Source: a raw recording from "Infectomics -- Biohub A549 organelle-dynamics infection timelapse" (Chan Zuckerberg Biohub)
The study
Live A549 human lung adenocarcinoma cells carrying fluorescent reporters were filmed on Mantis, a combined label-free and light-sheet microscope, under three conditions: uninfected, dengue virus (MOI 5) and Zika virus (MOI 5). Each condition has 81 fields from one well. Fields of a well can overlap, so they are not independent replicates.

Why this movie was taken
It is one field of the Zika condition (MOI 5), part of a collection recording cell and organelle dynamics during infection; it was not chosen for what it shows. Left panel: fluorescence, green = CAAX-mScarlet (plasma membrane), magenta = H2B-IFP (nucleus). Right panel: label-free phase of the same field, one plane. No channel reports which cells are infected. There are 11 frames, 120 min apart, from 5 h to 25 h after infection (taking the archive's 'hours post perturbation' as the first frame); 0.260 µm per pixel. Fluorescence is a projection that may not span the full cell depth, shown with gamma 0.7 and fixed contrast; the brightest parts can saturate. Bleaching, drift and focus were not corrected. Events shorter than 2 h can be missed.

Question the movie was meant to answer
What, if anything, changes in the cells' membranes, nuclei, shape, number and phase appearance between 5 h and 25 h after Zika virus infection?

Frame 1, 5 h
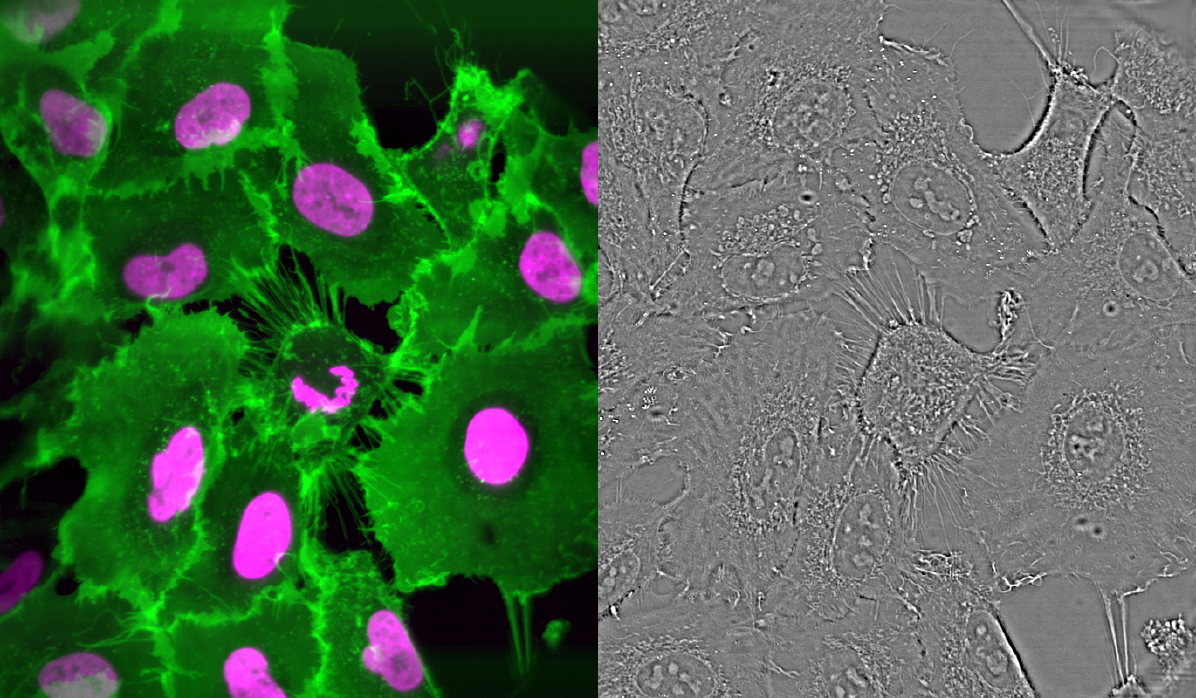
These A549 cells are lung epithelial tumour cells growing as a flat, patchy sheet, and at 5 h they look healthy and are still cycling. CAAX-mScarlet, anchored in the inner leaflet of the plasma membrane, outlines broad lamellae, ruffled and spiky overlapping borders, and thin fibres reaching into cell-free gaps. H2B-IFP marks chromatin, which fills smooth oval interphase nuclei. Phase shows their nucleoli, ringed by granular cytoplasm probably rich in mitochondria, lysosomes and lipid droplets.

The central cell is in mitosis. Its H2B is condensed into an open ring with no interphase nucleus around it, fitting prometaphase or a metaphase plate seen partly along the spindle axis. The cell has drawn in its margins, leaving a fan of retraction fibres that hold it to the substrate and typically guide spindle orientation and respreading. A small cell at the upper edge of the sheet has compact, fainter H2B and may be in poor condition.

In other work, Zika enters by endocytosis, replicates on remodelled ER around the nucleus, and can cause vacuolation, mitotic faults and death, usually many hours later. Nothing here marks infection, so this frame serves as an early reference, and later changes will need comparison with uninfected cells.

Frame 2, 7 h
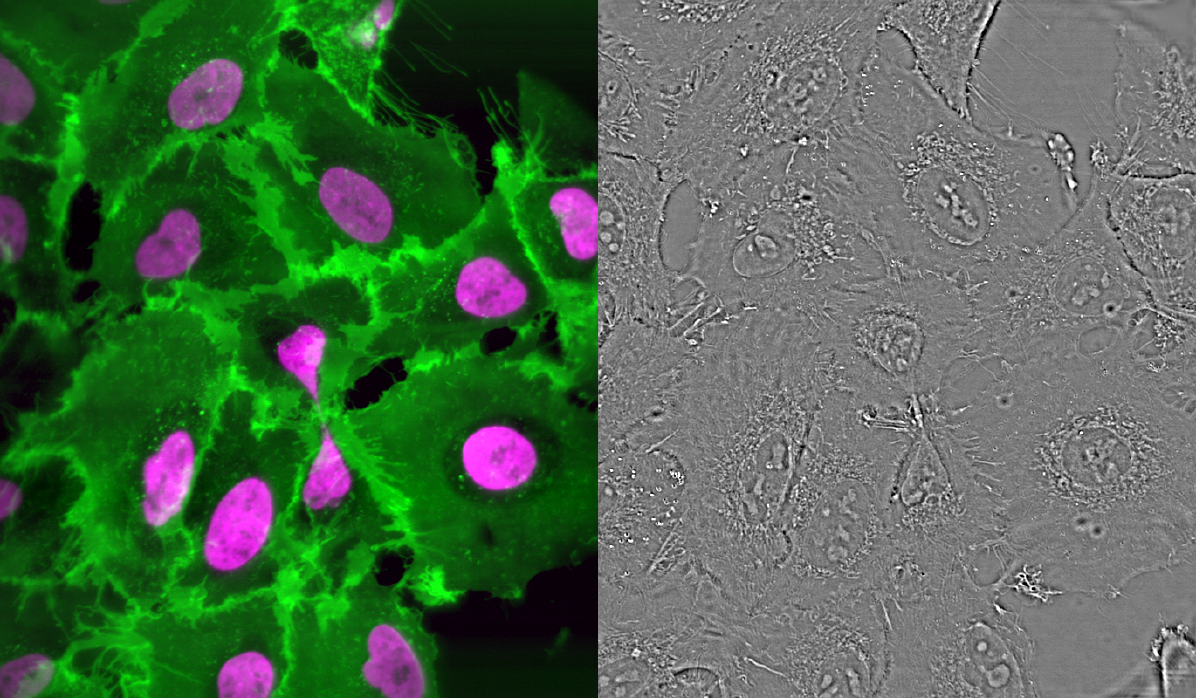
The central mitotic cell has divided but has not fully separated its chromatin. Both daughters have flattened and respread, largely closing the gaps their mother had left around her retraction fibres. Their H2B is decondensed, yet each nucleus is drawn into a teardrop pointing at its sister, and a thin H2B strand appears to join the tips through the narrow waist between the cells. This fits a chromatin bridge, probably from fused, entangled or incompletely replicated chromosomes. In other human cells, such bridges can delay abscission, and later break or make the furrow regress. A549 cells are aneuploid and missegregate without virus, so this is not evidence of a Zika effect.

The small cell at the sheet's upper edge has apparently crawled away, trailing retraction fibres, while its neighbour spreads a lamella into the vacated space. Such motility weakens my suggestion that it was failing. Its H2B, however, lies in at least two separate lumps, so it probably carries a fragmented or micronucleated nucleus from an earlier faulty division. The other cells show no clear vacuolation or rounding.

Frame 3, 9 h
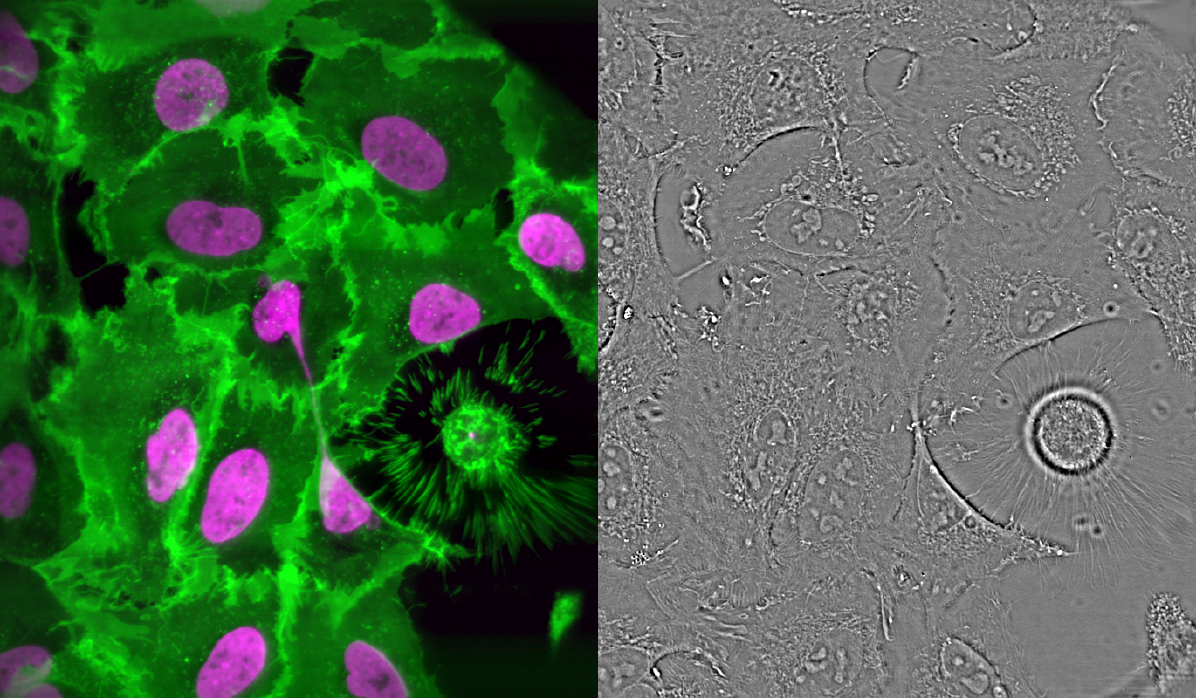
The large cell beside the dividing pair has rounded up, most likely to enter mitosis. It has gone from a broad, flat cell with a bright, smooth nucleus to a phase-dense sphere, leaving radial retraction fibres over its former footprint. Apoptosis or detachment could also round a cell, but its outline is smooth, with no obvious blebs or fragments. Its H2B has almost vanished apart from a small spot; this probably means its chromatin now sits above the projected depth, so its mitotic stage cannot be read.

The sister nuclei have moved apart without separating, stretching the H2B strand into a long, clear thread. This strengthens the chromatin-bridge reading and shows that DNA still spans the division site. Each nucleus also has a small, faint H2B body beside it, either a micronucleus or a nuclear bleb, fitting faulty segregation.

Around the upper gap, neighbours have spread further into the space the small cell left. No sheet-wide vacuolation is evident, and nothing here is specific to Zika.

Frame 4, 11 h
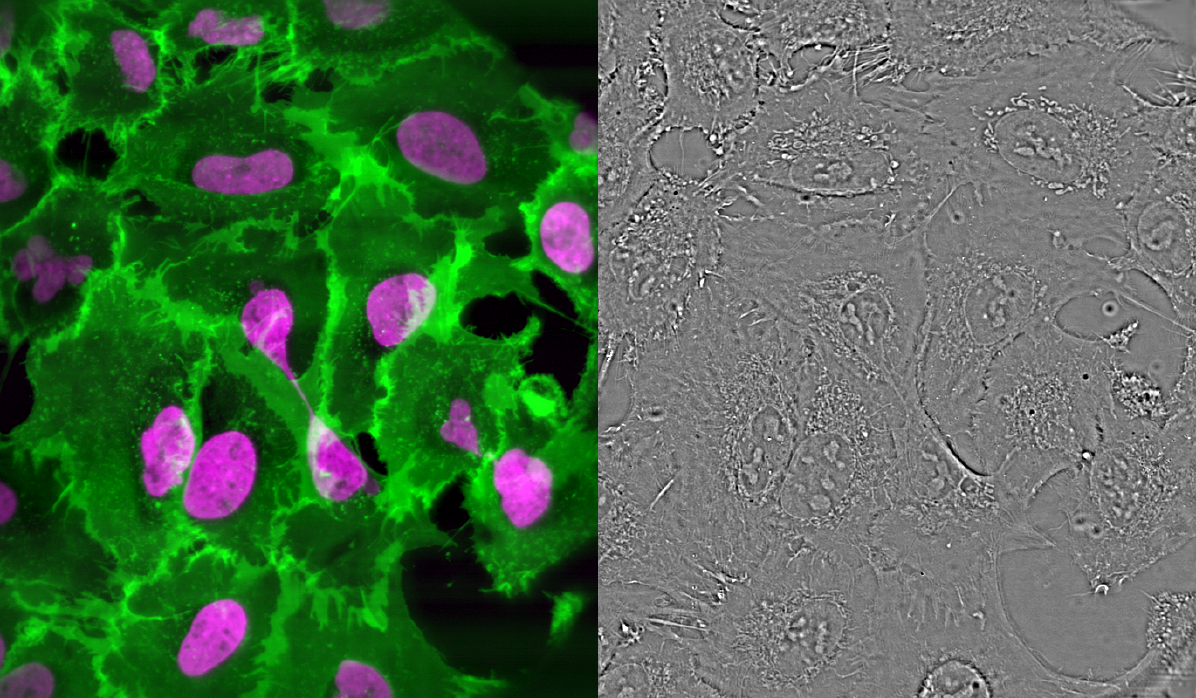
The rounded cell most likely completed a division, but with faulty segregation. Two spread cells now occupy its former footprint, supporting mitosis over death or detachment. Their nuclei are strikingly unequal: one is small, lobed and dim in H2B, the other larger, brighter and also lobed. The small nucleus tapers into a fine, beaded H2B strand that reaches its presumed sister through a CAAX-rich point where the two cells meet, so this division too has probably left a chromatin bridge. Uneven chromosome distribution, perhaps after a multipolar or lagging-chromosome mitosis, would explain the unequal sizes, but division itself fell between frames. A small, round CAAX-rich body beside them lacks clear nuclear H2B; it could be an anucleate fragment from this division or a dying remnant.

The earlier sisters remain joined by H2B, though their bridge is now shorter as the nuclei lie closer; each keeps its small side body. Abscission therefore probably remains incomplete or delayed.

At the opposite edge, a cell contains a dim, multilobed nucleus of unclear origin. Abnormal nuclei now appear in several cells, but aneuploid A549 cells make such errors uninfected, so Zika cannot be blamed from this field.

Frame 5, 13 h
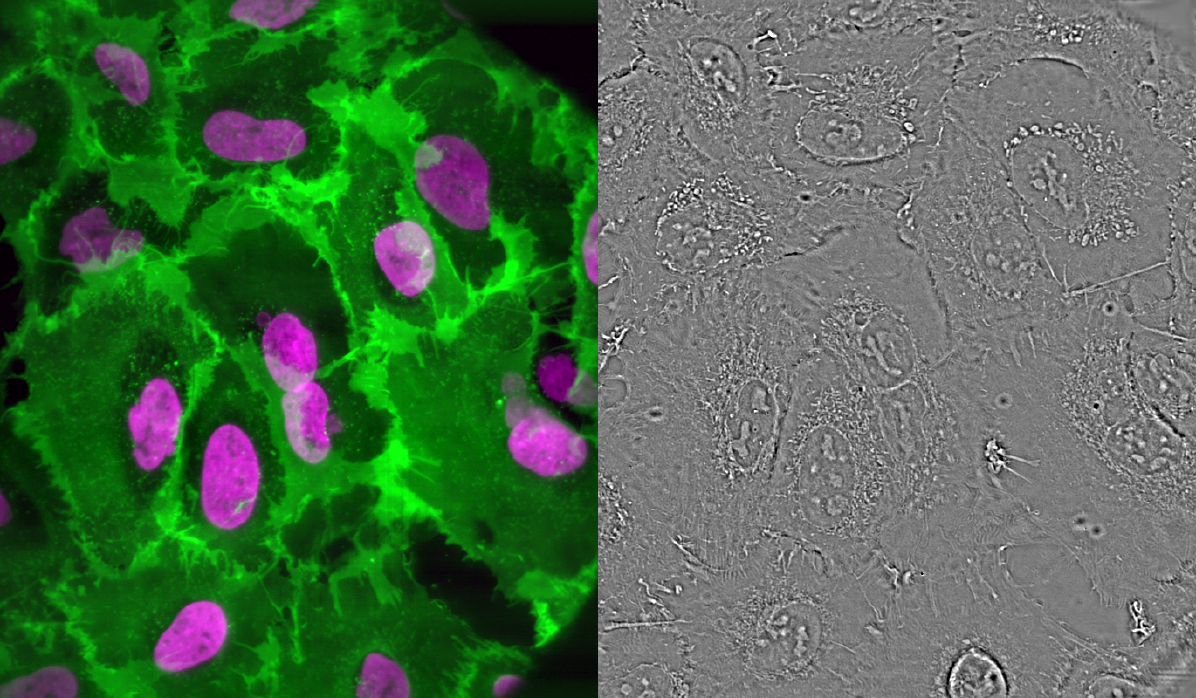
The two faulty divisions are probably drifting toward failed cytokinesis. The earlier sisters' nuclei have come together end to end, so the H2B thread that joined them is no longer visible. A bridge that had snapped would not by itself bring nuclei together; furrow regression or recoil of a short, intact bridge would fit better. CAAX shows no clear border between the nuclei, but overlapping lamellae blur the boundary, so a binucleate cell is not proven. Each nucleus still has its small H2B side body.

In the second pair, the border seen between the cells at 11 h is gone. The larger nucleus now carries a dimmer lobe pressed against it, and beyond that lies a second, still fainter H2B body, so the small bilobed nucleus has perhaps reached its sister and come apart. Granular cytoplasm surrounds all three, with no membrane visible between them, suggesting they share one cell. Its broad lamella has filled most of the nearby gaps. The CAAX-rich body beside them is no longer there and its fate is unknown.

The multilobed nucleus at the opposite edge is now more compact. The sheet remains well spread, without widespread vacuolation or rounding, and nothing here distinguishes Zika from spontaneous A549 division errors.

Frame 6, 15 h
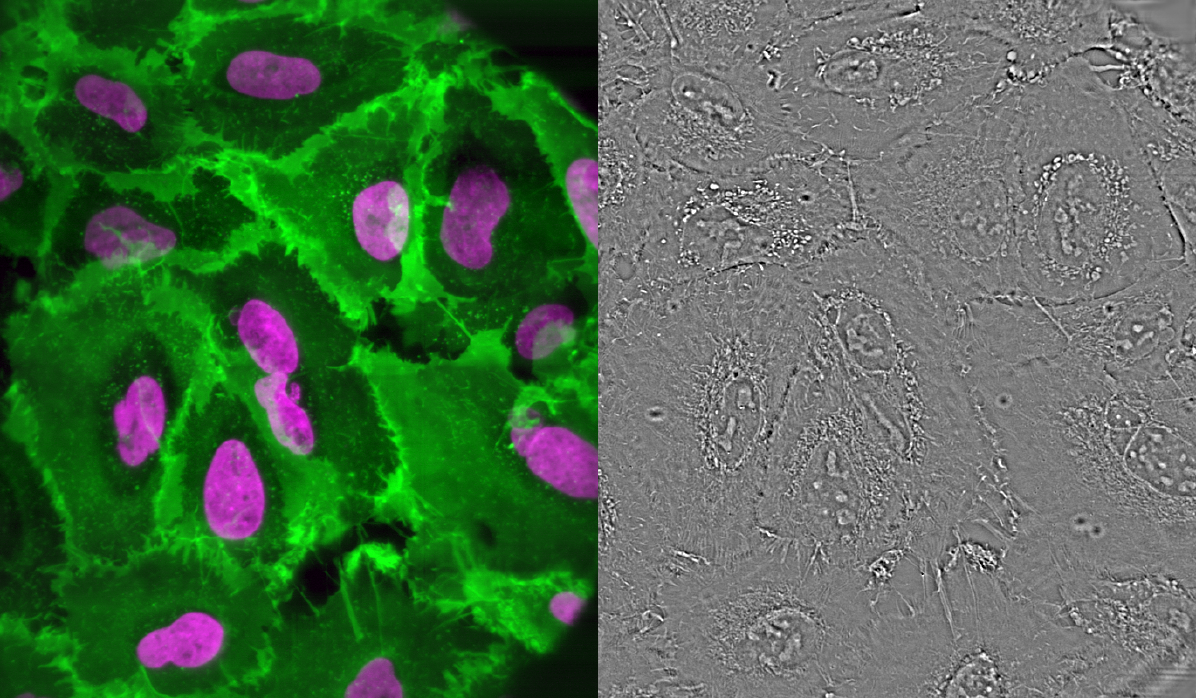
The earlier sisters still have not resolved their failed separation. Their nuclei remain end to end, and the lower one is now pinched near the junction, with its H2B side body brighter and pressed against it. Persistent H2B contact could pull on the envelope, but squeezing by overlapping neighbours is equally possible. With no CAAX border clear between them, a binucleate cell remains likely but unproven.

In the second pair, the inner lobe is now nearly continuous with the large nucleus, while the fainter outer body has its own rim and nucleolus-like dots in phase, as a micronucleus or small separate nucleus would. CAAX-rich folds curl around or over that outer body. This weakens my suggestion of shared cytoplasm: the folds could be a boundary, though dorsal ruffles or a neighbour's lamella would look similar.

The sheet keeps rearranging. Lamellae have closed much of one lower gap. Above the large cell the CAAX signal has thinned, but it is mostly above the level of bare substrate and phase shows no free cell edge, so a thin or CAAX-poor cell probably covers most of that space. Several other nuclei are more indented, plausibly through crowding and migration. Phase-bright granules ring the upper right cell's nucleus more evenly; they are probably lipid droplets or lysosomes. They were already abundant at 13 h, so they do not identify infection.

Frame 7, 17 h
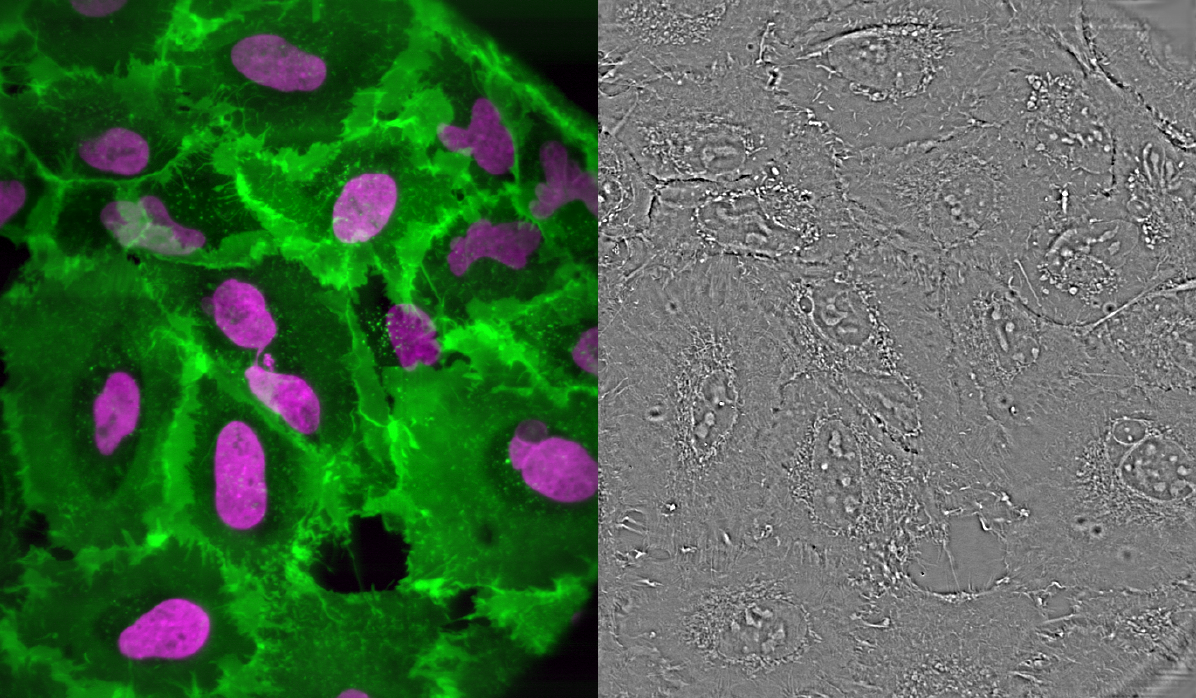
The first sisters' chromatin bridge appears to have survived. Their nuclei have moved apart again, and a thin H2B strand still runs between drawn-out tips, with the small H2B body beside it. Their end-to-end contact was temporary, and either a delayed abscission or a binucleate cell remains possible. Both nuclei probably shift with their cytoskeletons while the strand tethers them.

In the second pair, the CAAX folds over the faint outer body have gone, so they were probably ruffles or a neighbour's lamella. The large nucleus, its lobe and the separately rimmed faint body again sit in one granular zone, strengthening the idea of one cell with several nuclear compartments.

A nucleus from beside the large cell has apparently moved inward toward the central cells, roughly 35 µm in 2 h if it is the same one, becoming wrinkled; its cell carries little CAAX, so its cytoplasm looks almost like a gap. Several nuclei toward the upper edge are now deeply lobed or creased. Migration and crowding could fold them by changing cytoskeletal tension; a viral cause is possible but untested. Below, lamellae have withdrawn, leaving a clean-edged gap of about 300 µm². No widespread vacuolation or death is visible.

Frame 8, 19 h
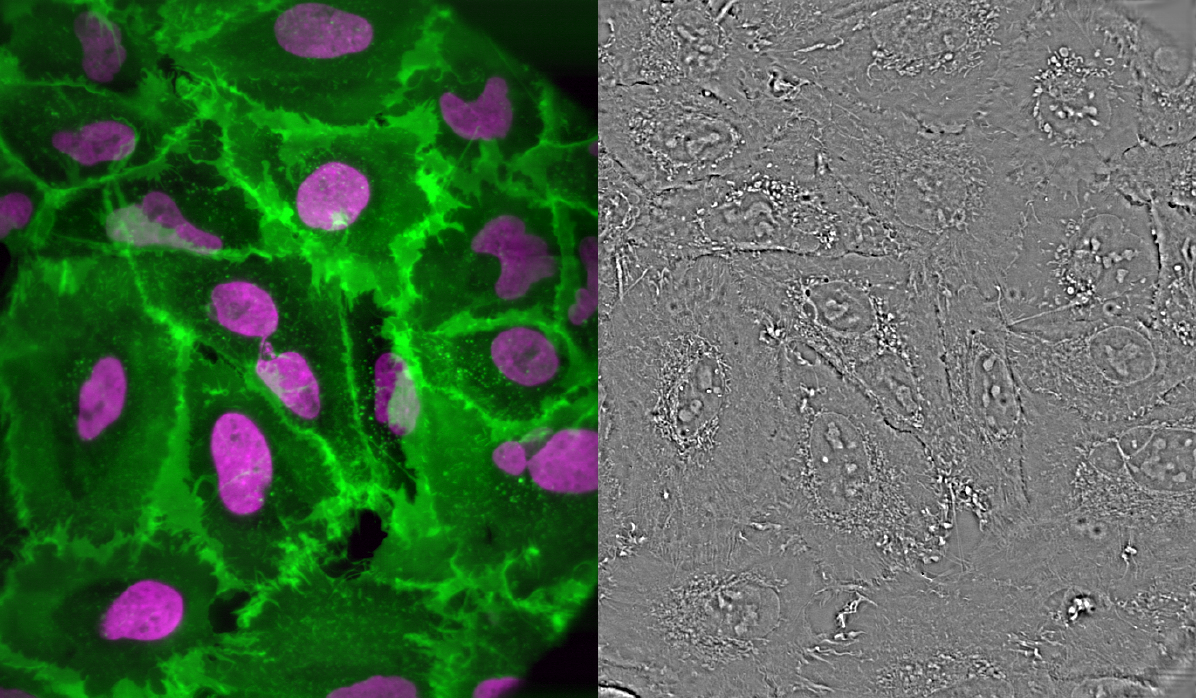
The first sisters remain tethered. Their chromatin bridge is now a short stalk with the small H2B body lodged in it, and the lower nucleus has a puckered tip where the stalk enters, as though the DNA link were pulling on its envelope. No cut is visible at least 12 h after division.

In the second pair, the lobe on the large nucleus has rounded up and is held by a narrow neck. Its H2B is almost as bright as the main nucleus, so it now behaves as a bleb or lobe of that nucleus. The fainter body, less than half as bright on the display scale, sits in the cleft between them with its own rim in phase, and is probably a separate micronucleus or small nucleus.

Some nuclear folding is reversible. The wrinkled nucleus beside the central cells is now smooth and elongated in a narrow, CAAX-poor cell partly overlapped by a neighbour's CAAX-rich lamella. That favours changing mechanical load over lasting damage for this nucleus. Two nuclei toward the upper right have simpler, heart or kidney outlines, but they are still about as indented as before.

Neighbours have also sent lamellae and thin fibres into the lower gap, shrinking it, while a small one opened nearby. These cells remain motile and well spread, without widespread vacuolation or rounding. Phase-bright granules still cluster around some nuclei, but they do not identify infection.

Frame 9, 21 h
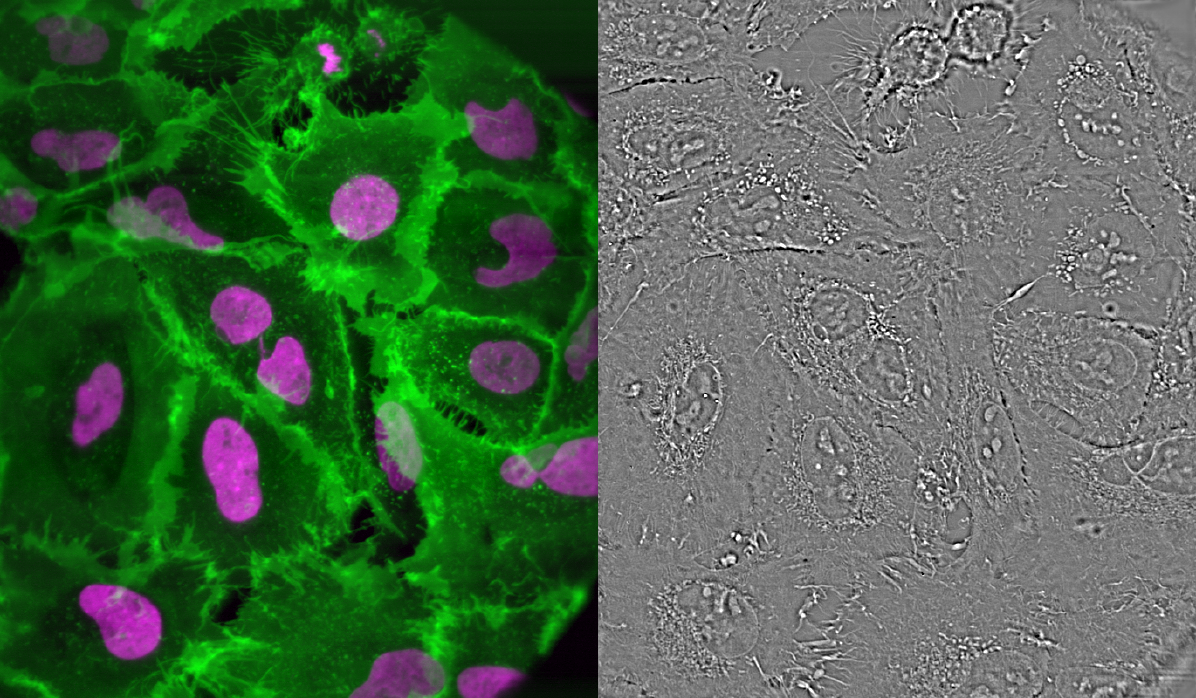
The large cell at the sheet's upper edge has rounded and is most likely finishing mitosis. At 19 h it was flat with a smooth interphase nucleus; now phase shows two touching spheres over radial retraction fibres, with compact H2B in each, fitting late anaphase or cytokinesis. One H2B mass is much fainter, perhaps because it lies outside the projected depth, so unequal segregation cannot be inferred. Death is less likely, although its granular surface leaves that possible. Cells can therefore still enter division late in the movie.

The first sisters keep their chromatin bridge, now a thin strand entering a notch in the lower nucleus.

Toward the right, one kidney-shaped nucleus has narrowed its indentation into a C around granular cytoplasm, so the folding already present there at 17–19 h persists. In other work on A549 cells, Zika replication vesicles gathered on one side of the nucleus, at the microtubule-organizing centre, in about 80% of infected cells by 24 h, and vimentin and microtubule cages surround such clusters (PMC13288479). A cluster like that might press on a nucleus, but so could crowding or an ordinary centrosome-organelle cluster, and no marker here decides it.

